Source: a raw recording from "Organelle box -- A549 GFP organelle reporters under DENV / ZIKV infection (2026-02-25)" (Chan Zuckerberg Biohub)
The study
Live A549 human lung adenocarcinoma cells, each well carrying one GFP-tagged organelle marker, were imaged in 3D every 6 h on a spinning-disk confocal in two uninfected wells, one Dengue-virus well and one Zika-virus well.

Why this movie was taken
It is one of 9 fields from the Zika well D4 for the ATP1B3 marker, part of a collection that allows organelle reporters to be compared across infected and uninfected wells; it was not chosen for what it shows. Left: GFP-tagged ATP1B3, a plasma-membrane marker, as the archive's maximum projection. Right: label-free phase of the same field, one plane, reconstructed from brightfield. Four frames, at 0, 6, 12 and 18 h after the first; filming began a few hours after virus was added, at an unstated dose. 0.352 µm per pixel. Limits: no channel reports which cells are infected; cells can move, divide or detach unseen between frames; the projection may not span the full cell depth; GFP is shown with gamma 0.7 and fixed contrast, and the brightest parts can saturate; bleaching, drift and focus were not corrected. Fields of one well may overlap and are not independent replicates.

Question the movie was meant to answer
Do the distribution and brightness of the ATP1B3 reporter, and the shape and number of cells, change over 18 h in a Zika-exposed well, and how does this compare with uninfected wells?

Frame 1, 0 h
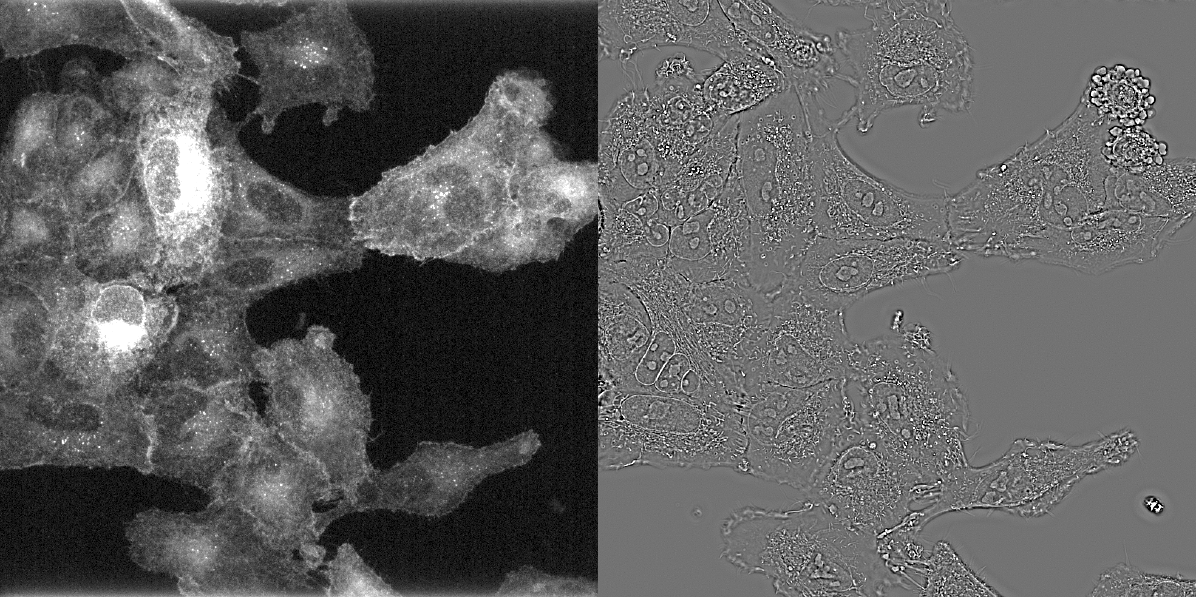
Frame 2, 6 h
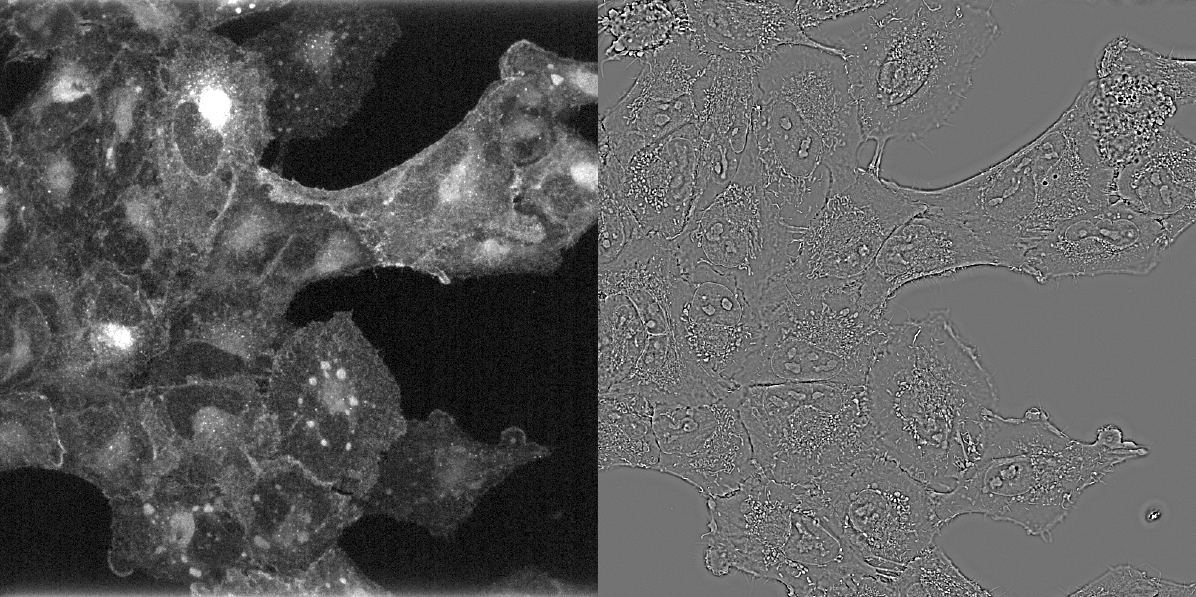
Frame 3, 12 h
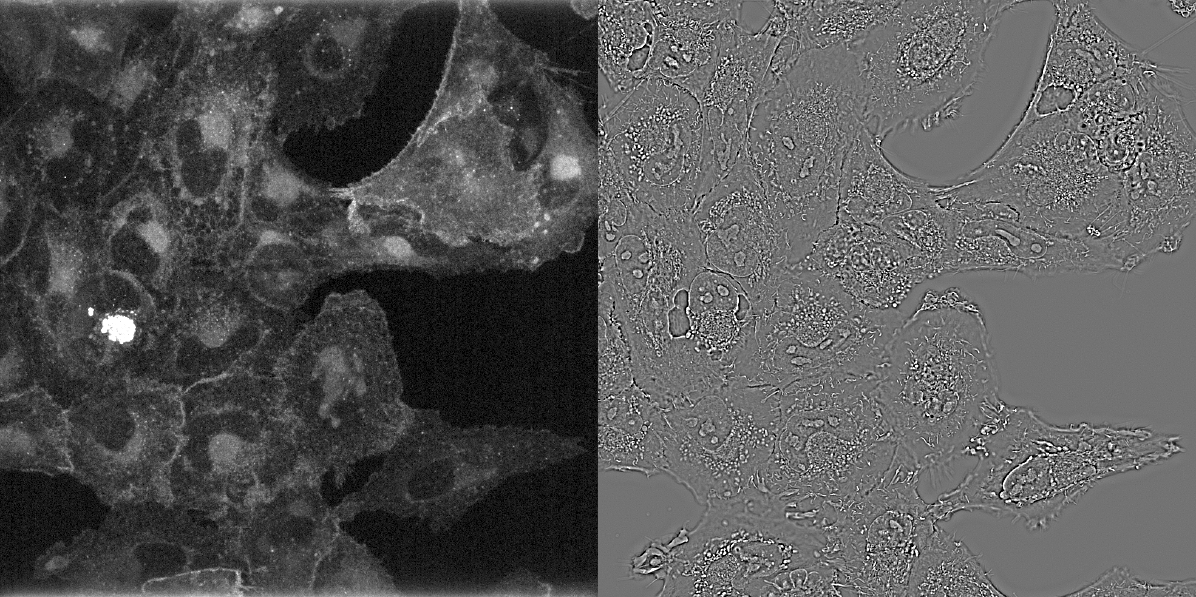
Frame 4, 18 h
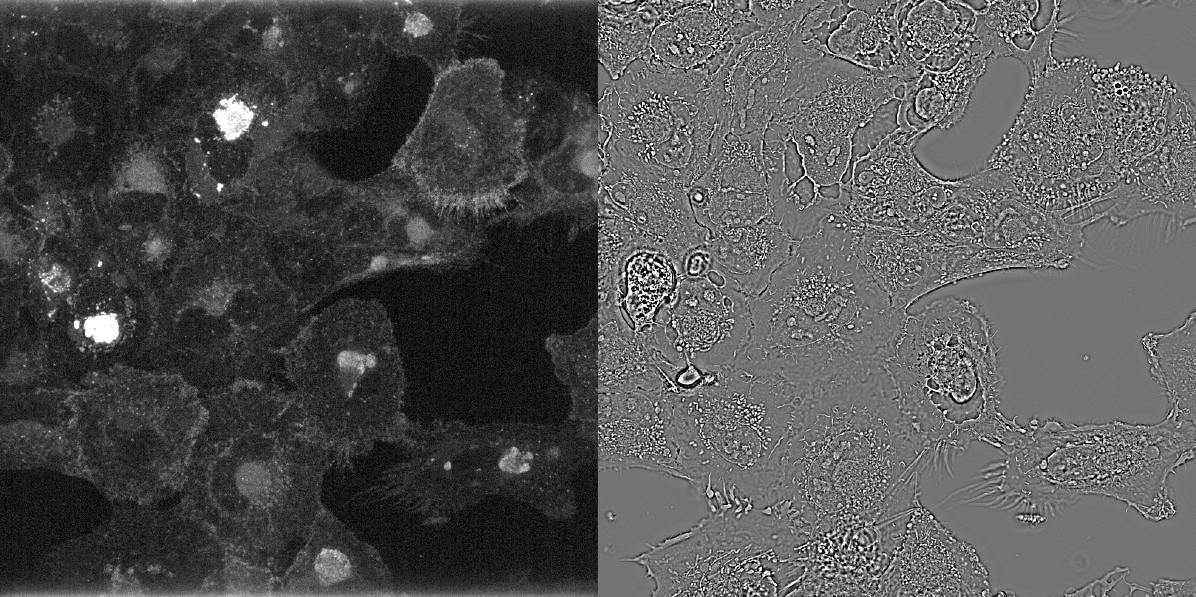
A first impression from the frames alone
ATP1B3 drains from surfaces and contacts across the whole population while compact internal stores appear in a subset. Seen: diffuse ATP1B3 falls in every interval, to about a third of its start by 18 h (earlier measurement). The loss includes cells that never show a bright clump. A second Zika field fell to under half, while four uninfected fields ended at about 90-115%. Inference: loss is broader and earlier than clump formation, so trapping in clumps cannot alone explain it. Reduced reporter synthesis with normal turnover, faster endocytosis and degradation, or signals from infected to uninfected neighbours could contribute. From established knowledge, the β subunit is needed for pump delivery to the surface, so a matching loss of endogenous protein could disturb ion and volume balance. Caveats: one Zika well, no infection marker, fixed contrast, and thinning of spreading cells or focus differences could contribute.

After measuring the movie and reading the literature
Sodium-pump reporter fades in a Zika-exposed well
In three of three fields from one Zika-exposed well, a fluorescent sodium-pump subunit faded to about 30-47% of its starting brightness over 18 hours, both near the nucleus and elsewhere in the cells, while one field from each of two uninfected wells did not fade.

The cause cannot be tested here: there is one Zika well, no infection marker, no z-stack and no synthesis or turnover readout. ATP1B3 is a β subunit of the sodium pump, needed to bring the pump to the surface (established knowledge).

The fading is real in the projected images. Median cell signal fell to .31, .29 and .47 of its start by 18 h in 3 of 3 Zika fields, against .99 and 1.18 in one field from each of two uninfected wells; one Dengue field held to 12 h, then fell to .72. By 18 h, 89-97% of Zika cell regions lay below their field's initial lower quartile, against 25-30% uninfected. These are regions, not tracked cells.

Its start is less certain than the reader said. At 6 h one uninfected field dipped as far (.86) as one Zika field (.85), and that Zika field's summed signal had not fallen. Loss is clear from 12 h.

Both cells I followed lost signal. An isolated, blebby cell kept its area, formed no bright clump and fell to .26. In the other, periphery and juxtanuclear region fell together to 12 h; at 18 h a clump lifted their ratio from 2.2 to 5.9 while the central signal was .29 of its start. That cell already had bright puncta at 6 h, so loss before compaction is not shown.

The title needs correcting: loss is not confined to surfaces. Juxtanuclear peaks fell to .42-.45, though less than other regions in 2 of 3 fields. Contact-specific loss was not shown; that measure did not separate conditions. Compact objects held only 3-12% of signal, and their share rose from 0 to 18 h in only 1 of 3 Zika fields. Trapping therefore cannot account for the fading.

Maximum projection could distort amounts: flattening or spreading through depth lowers a brightest-slice value. Uninfected cells spread without dimming and the isolated cell kept its area, which argues against this without excluding it. Run-wide bleaching is unlikely because controls hold.

I infer reduced host protein synthesis with continuing turnover as the likeliest main cause. Zika cut A549 protein synthesis by 34% at 24 h and 64% at 48 h. An apparent half-life near 9 h looks fast for that, so faster degradation is the main rival, with precedents in West Nile virus and, for β1, high CO2. Paracrine loss has an influenza precedent.

The record does not report this. The nearest paper opened is Zika translation shutoff in A549; what is left as new is the fading of this reporter. Replicate wells, another GFP marker, surface biotinylation and a cycloheximide chase would decide.

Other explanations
1. Faster endocytosis and degradation, about 25%, may coexist. For: puncta at 6 h in 3 of 3 Zika fields, including the followed main cell, and compact share peaking then; juxtanuclear signal retained better than tile medians in 2 of 3 fields; β1 is rapidly degraded in A549 under high CO2; West Nile virus degrades claudin-1 and JAM-1. Against: juxtanuclear/periphery ratio did not rise before 18 h in the one cell measured, but its discs were not placed on the puncta.
2. Signals to uninfected neighbours, about 10%. For: nearly all regions dim; influenza precedent in a review; about half of live A549 remained uninfected at MOI 1. Untestable here; most cells may simply be infected.
3. Trapping in clumps, under 5%. Compact objects hold 3-12% of Zika signal; saturation hides a little more.
4. Bleaching or run-wide lamp change, under 3%: uninfected fields hold. Well-specific illumination, focus or z-range error, about 7%: bright clumps persist and filopodia stay sharp, but z-stacks are needed.
5. Projection effect, about 8%: a maximum projection takes the brightest slice, so flattening, or spreading of signal through depth, could lower it without loss of protein. Against: uninfected fields spread more (.58 to .91) without dimming, and the isolated cell kept its area.
6. Non-viral difference of well D4, toxicity or dying cells, about 12%. One well; the isolated cell is blebby; Zika fields started at mean 211-247 against 137 and 210 uninfected.

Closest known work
Nearest opened: PMC8265652 (passages): Zika in A549 causes host-translation shutoff; same virus and cell line. Left as new: fading of a pump-subunit reporter in live cells, its breadth, and its timing.
PMC5225315 (passages): flavivirus translation repression, dengue in A549, Zika in Huh7; no pump.
PMC3359987 (passages): West Nile virus causes endocytosis and lysosomal degradation of claudin-1 and JAM-1; other virus and proteins; dengue-2 caused no significant loss.
PMC5394420 (review passages): influenza lowers Na,K-ATPase, also in non-infected neighbours; other virus.
PMC8283768 (passages): β subunit degradation in A549 under high CO2; no virus, β1 not β3.
PMC7363852 (passages): pump inhibitors block Zika; passages returned gave nothing on pump abundance after infection.
PMC7403212 (passages): Zika proteomics; only a reference-list entry came back, data tables not checked.
PMC7073107 (not opened; abstract): β subunit ER retention under hypercapnia.

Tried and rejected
Contact-ridge measure: did not separate conditions, contaminated by puncta; inconclusive. 'Noclump' field value: excludes all pixels above 300, so it removes bright ordinary cell bodies at 0 h; it gives a milder fall (Zika .51, .66, .72; uninfected 1.09, 1.15; DENV .92) and is biased towards less change, but points the same way. Connected-component cell sums: cells merged; replaced by fixed circles. Dengue doublet: 1, 1.17, .95, .68, edge-cropped and apparently three cells at 18 h, not a clean test. Half-life search refused. I withdraw from my first draft the claims that loss clearly begins in the first interval and that it precedes compact structures: the control dips at 6 h and puncta are already present at 6 h.

